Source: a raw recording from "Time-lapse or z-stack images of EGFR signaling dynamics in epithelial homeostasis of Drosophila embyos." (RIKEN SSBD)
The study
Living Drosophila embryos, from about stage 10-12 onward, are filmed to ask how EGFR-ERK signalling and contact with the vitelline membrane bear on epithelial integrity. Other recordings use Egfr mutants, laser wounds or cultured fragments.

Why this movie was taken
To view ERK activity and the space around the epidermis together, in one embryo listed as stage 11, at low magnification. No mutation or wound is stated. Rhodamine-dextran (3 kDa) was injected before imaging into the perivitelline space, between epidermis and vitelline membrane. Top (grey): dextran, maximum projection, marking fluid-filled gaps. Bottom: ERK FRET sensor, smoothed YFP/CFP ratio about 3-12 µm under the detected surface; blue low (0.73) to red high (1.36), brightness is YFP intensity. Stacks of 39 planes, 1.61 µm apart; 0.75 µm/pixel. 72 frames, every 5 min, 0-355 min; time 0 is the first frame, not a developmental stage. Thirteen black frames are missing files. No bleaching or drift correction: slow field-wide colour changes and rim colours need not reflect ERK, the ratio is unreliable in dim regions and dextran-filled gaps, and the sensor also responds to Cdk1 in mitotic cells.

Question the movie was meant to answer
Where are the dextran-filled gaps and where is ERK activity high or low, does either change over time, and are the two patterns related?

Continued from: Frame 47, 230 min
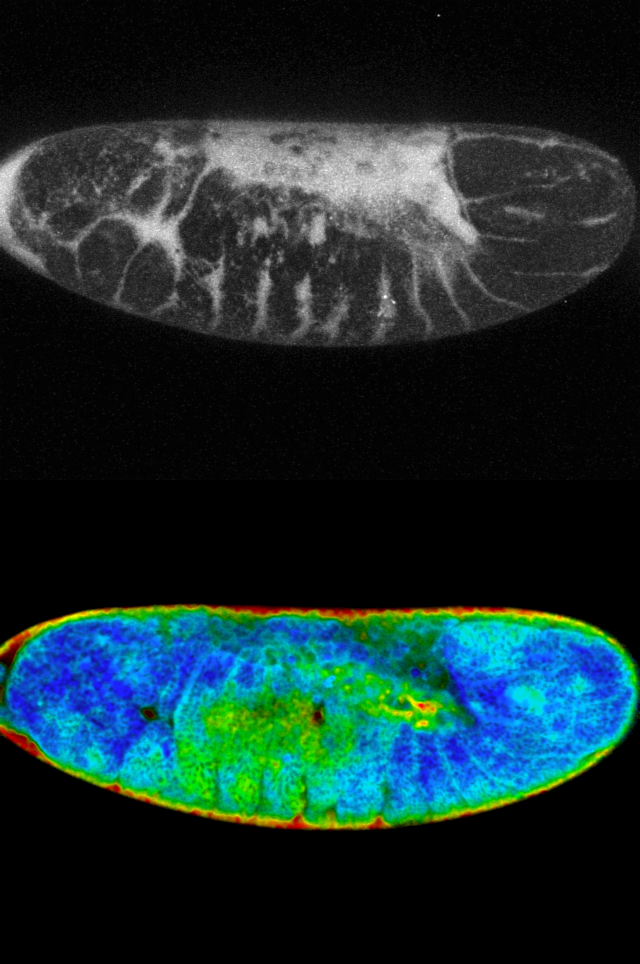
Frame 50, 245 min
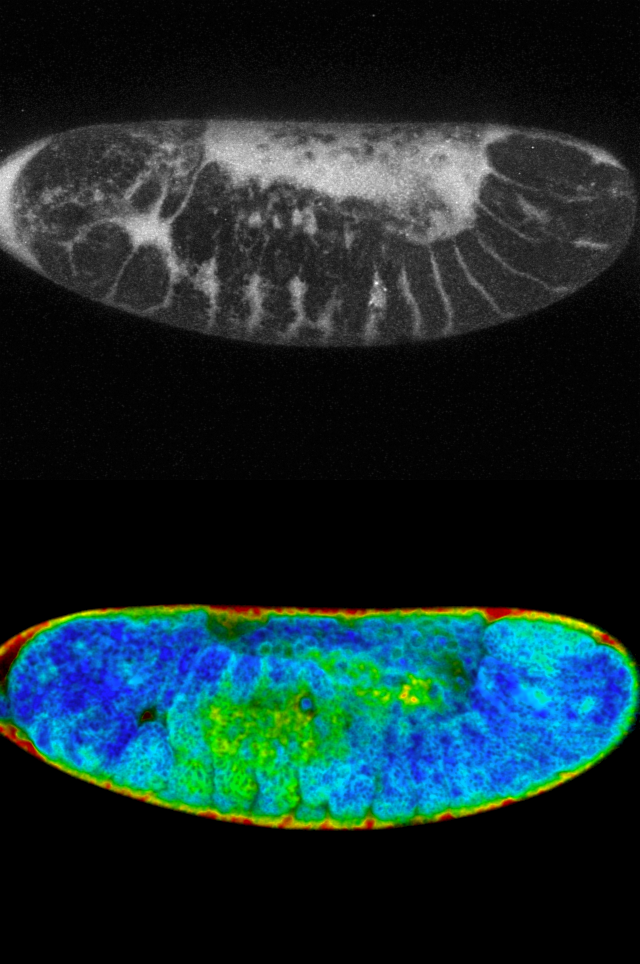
Germ-band retraction is uncurling the germ band's bend. The tail's dorsal edge withdraws another 25-30 µm, while the ventrolateral clefts move only about 5-8 µm toward the head. The sharp cleft between trunk and tail opens by 240 min into a rounded bay, which the posterior segments now ring with fanned grooves. These grooves had merged dorsally into the dextran haze. They now end at a smooth margin, probably the boundary between epidermis and amnioserosa.

Large round cells, mostly low in ratio, become clearer within the exposed dorsal area and are probably amnioserosa. Its hot spot loses its highest values and shifts slightly forward, so high ratio is not uniform there.

The largest dorsal trunk pocket splits as tissue reattaches across it, and the fourth ventral cleft fades. At the dividing pocket, the ratio flips from very high to low within 10 min, as expected of an unreliable gap signal. The midlateral ERK band and the patches between ventral clefts persist, so ERK remains regional rather than following detachment.

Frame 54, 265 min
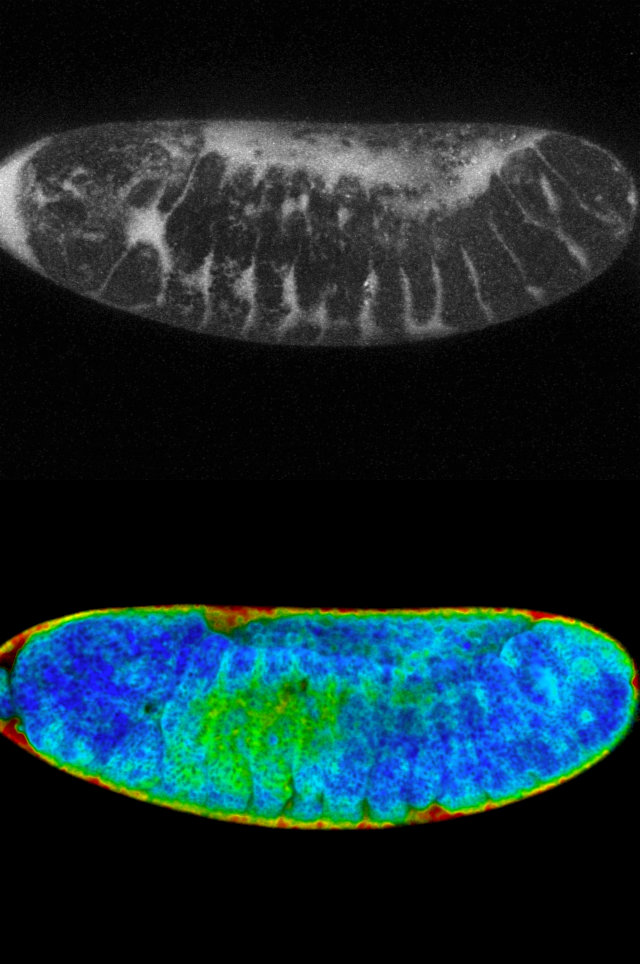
Germ-band retraction is nearing completion on this side. The tail's dorsal edge withdraws about 40 µm in 20 min, close to its earlier pace. The trunk-tail bay opens into a shallow arc as its ventral margin rises roughly 25 µm dorsally, and the fanned posterior grooves swing closer to dorsoventral as the bend straightens.

Several of these grooves, which met the margin at 245 min, now end short of it behind a band of mostly apposed tissue. Farther forward, the dorsal epidermal edge becomes notched by short clefts, probably the dorsal ends of segment boundaries. Two posterior ventral clefts join into a U by 255 min and stay joined, while furrows around a ventral head lobe fade.

The last remnant of the amnioserosa hot spot, which has been shrinking since about 205 min, falls below its former high range by 255 min and is gone by 265 min. The end of a gradual decline, it is not a sudden collapse. As the epidermal margin crosses this region, displacement or changed sampling depth could explain the loss as readily as falling ERK. Anterior midlateral ERK stays raised, whereas posterior segments remain low on both sides of their clefts, so ERK activity still follows region rather than detachment.

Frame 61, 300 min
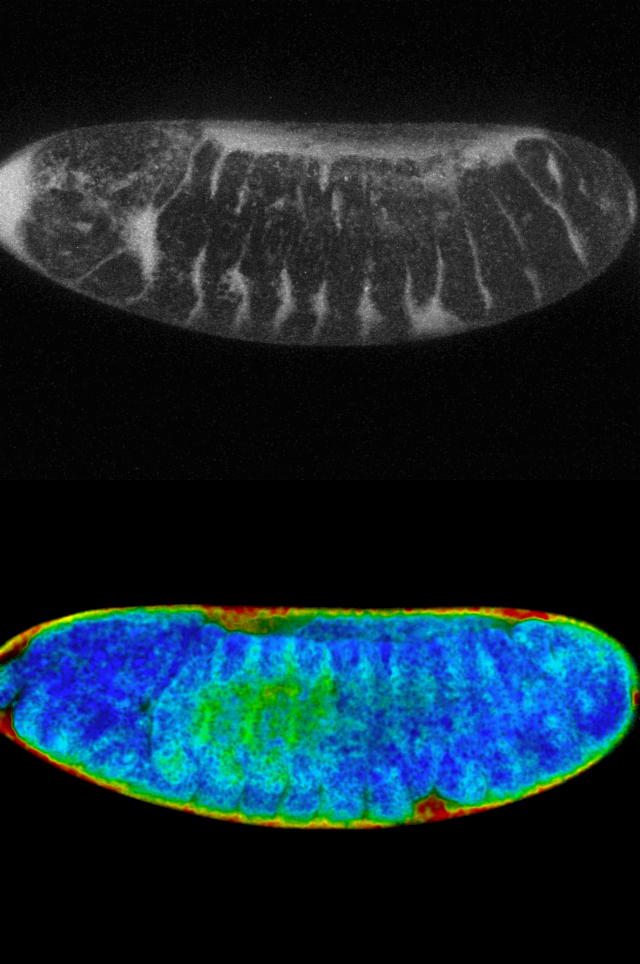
Germ-band retraction slows as it reaches its end, and the lateral epidermis now lengthens toward the dorsal side. Tail segments shift no more than about 8 µm toward the posterior pole in 35 min, while they rise roughly 8-20 µm dorsally, the trunk-tail arc straightens and its margin rises some 25 µm. The anterior dorsal margin also advances about 10-15 µm without a matching shift of the ventral clefts, so rigid rolling cannot explain it. Cell elongation or early dorsal closure could; the fluid band over the amnioserosa narrows.

Clefts deepen along the dorsal margin until about 290 min, then several shorten. Midlateral pockets narrow into slits, and dextran outlines thin beside the ventral clefts, consistent with reattachment, while fluid fills the base of the posterior U.

Raised ERK persists midlaterally but weakens between the anterior ventral clefts even as those cells reattach. Its straight, nearly stationary posterior limit could be partly an imaging boundary, so the earlier anterior-posterior contrast needs caution. Fine dorsal ratio stripes may partly follow the clefts and cannot be assigned to ERK.

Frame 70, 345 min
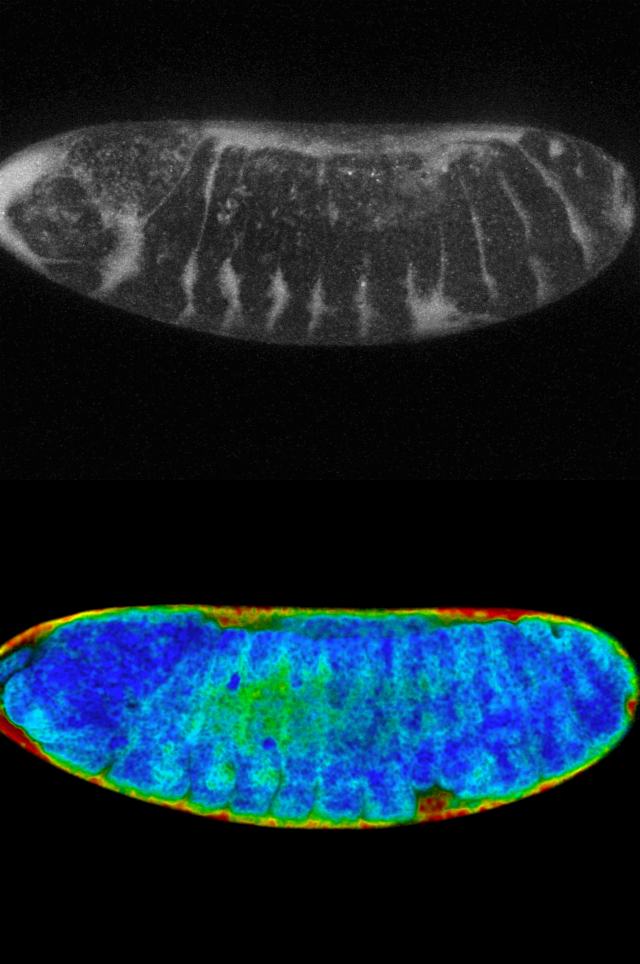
Germ-band retraction along the body axis has essentially stopped, and the main anteroposterior movement is now in the head. The posterior dorsal margin still rises about 10-15 µm, mostly by 315 min, as the lateral epidermis keeps extending dorsally. The pocket behind the gnathal lobes shifts about 20 µm forward and tilts anteroventrally, while the lobe ahead of it is squeezed and its bounding furrow swings almost horizontal. The trunk clefts follow by only about 7 µm anteriorly and less behind, too graded for rigid drift. This fits gnathal segments gathering forward, probably preparing for head involution.

The foremost trunk boundary becomes continuous: its dorsal and ventral clefts are joined by a thin line from 310 min, which then fills. Round cells beside the second ventral cleft lose their outlines, probably flattening back, while a small cluster becomes outlined midlaterally by 345 min.

A compact low-ratio spot appears beside that cluster within the raised ERK field, so this local detachment brings no ERK rise, though sensor readings there are unreliable. The midlateral field loses about a quarter of its area and of its excess over the tail, yet stays regional, and weakly raised patches persist between anterior ventral clefts.

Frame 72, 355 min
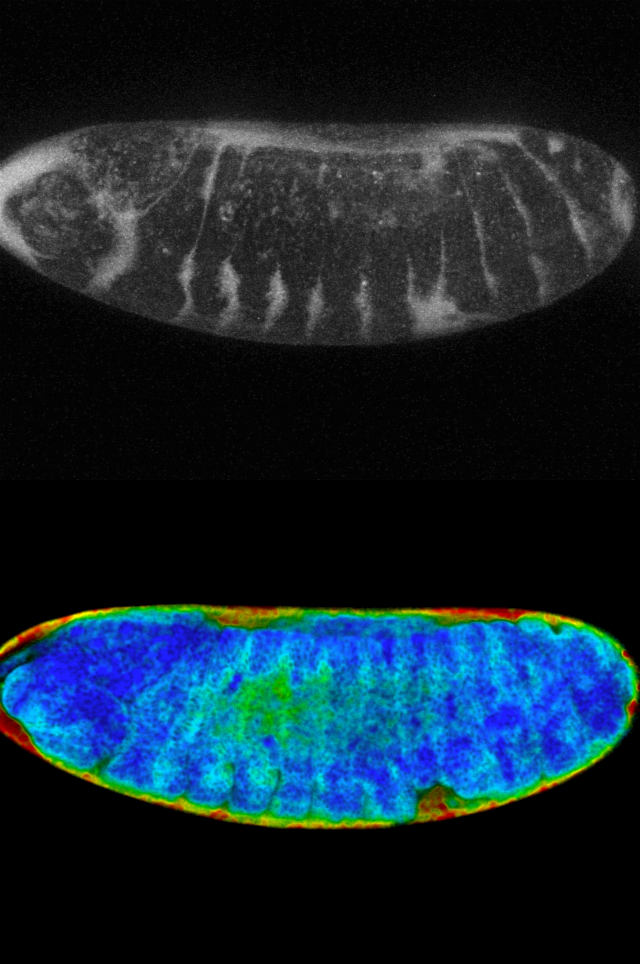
The gnathal region keeps remodelling while the trunk holds nearly still. The fluid pocket behind the gathering lobes narrows into a curved crescent, and the almost horizontal furrow beneath the lobe ahead of it shortens to a faint trace by 355 min. The fine curved dextran lines already crossing that lobe persist, probably because its surface is buckled away from the membrane as neighbouring tissue packs against it. This continues the forward gathering, but involution itself is not visible. The lobe stays mostly low in ratio, so its fluid contours bring no clear ERK rise.

The foremost trunk boundary remains continuous and the ventral clefts barely change, as expected once retraction has ended. The midlateral ERK field shrinks a little further but persists around its compact low-ratio spots.

Over the whole movie, gaps and raised ERK coincided most clearly at the early tracheal pits. The lateral trunk field then rose mostly in apposed epidermis during early retraction and later declined, while grooves, head pockets and transient cell outlines formed or closed without consistent ERK changes. Regional identity therefore probably explains ERK better than detachment does, although readings in gaps are unreliable and causality was not tested.

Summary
The epidermis is one epithelial sheet that seals against the vitelline membrane or pulls away from it, while EGFR ligands known from other work activate ERK regionally. From 0 to 80 min, fluid filled the head furrows and a row of probable tracheal pits, whose surrounding cells had a raised ERK ratio; smaller ventral patches faded within about 50 min. By 120 min the two middle pits were only traces, while the first slit and a fourth pocket remained, and all four ERK patches persisted. Germ-band retraction probably began by 120-145 min, was clear by 170 min and had nearly ended by 300 min, exposing fluid over the probable amnioserosa. Between 145 and about 200 min the lateral trunk ratio rose markedly while the tail's fell slightly. Trunk cells meanwhile folded into segmental clefts from about 185 min, and posterior grooves fanned round the bend, then straightened. Raised ERK formed patches between ventral clefts and, by about 230 min, a midlateral band whose excess over the tail roughly halved by the end. A hot strip in probable amnioserosa grew from about 135 min, peaked near 200 min, shrank and was gone by 265 min. Late on, the gnathal lobes gathered forward, perhaps preparing for head involution.

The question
The movie answers this partly. It shows clearly where gaps lie: head furrows and tracheal slits at 0 and 80 min, the dorsal wedge and first clefts at 185 min, and segmental grooves at 245 and 355 min. Both patterns change. Early on they coincide around the tracheal pits: across the pit row, dextran and ratio correlate moderately at 0-95 min (rank correlation 0.25-0.5), then hardly at 120 min (0.1), as pits close under persistent ERK patches. Around the later trunk clefts the correlation is near zero or slightly negative, and at 355 min posterior clefts cross low-ratio tissue. Gaps alone therefore do not predict high ERK. Unreliable ratios within gaps, uncorrected slow colour changes and a single embryo leave cause, and any weak relation, unresolved.

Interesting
1. Groups of cells became dextran-outlined and smooth again; one head lobe did so for about 40 min. Synchronised mitotic rounding could briefly loosen epidermal contact. The reversal is visible, but mitosis is a guess with moderate-to-low confidence. Histone and membrane markers imaged with dextran, plus a *string* mutant, would test it.

2. The probable amnioserosa strip had a very high ratio during retraction, then lost it gradually from about 205 min, and it was gone by 265 min. ERK there might accompany retraction, which fails in *Egfr* mutants (PMC6945037). Confidence is low: in a companion embryo the same tissue also goes high and then loses the signal by about 255-270 min, but there the high ratio lies in round bodies a few micrometres across, as yolk granules under a thin sheet might. A non-phosphorylatable control sensor, dpERK staining and amnioserosa-specific EGFR inhibition would help.

3. Segment boundaries formed in pieces: the foremost joined its dorsal and ventral clefts only by about 310 min, while several neighbours kept an apposed midlateral gap overlapping raised ERK. ERK might delay folding there, but posterior boundaries and scattered fluid make this speculative. Local optogenetic ERK activation or inhibition, with myosin imaging, would test it.

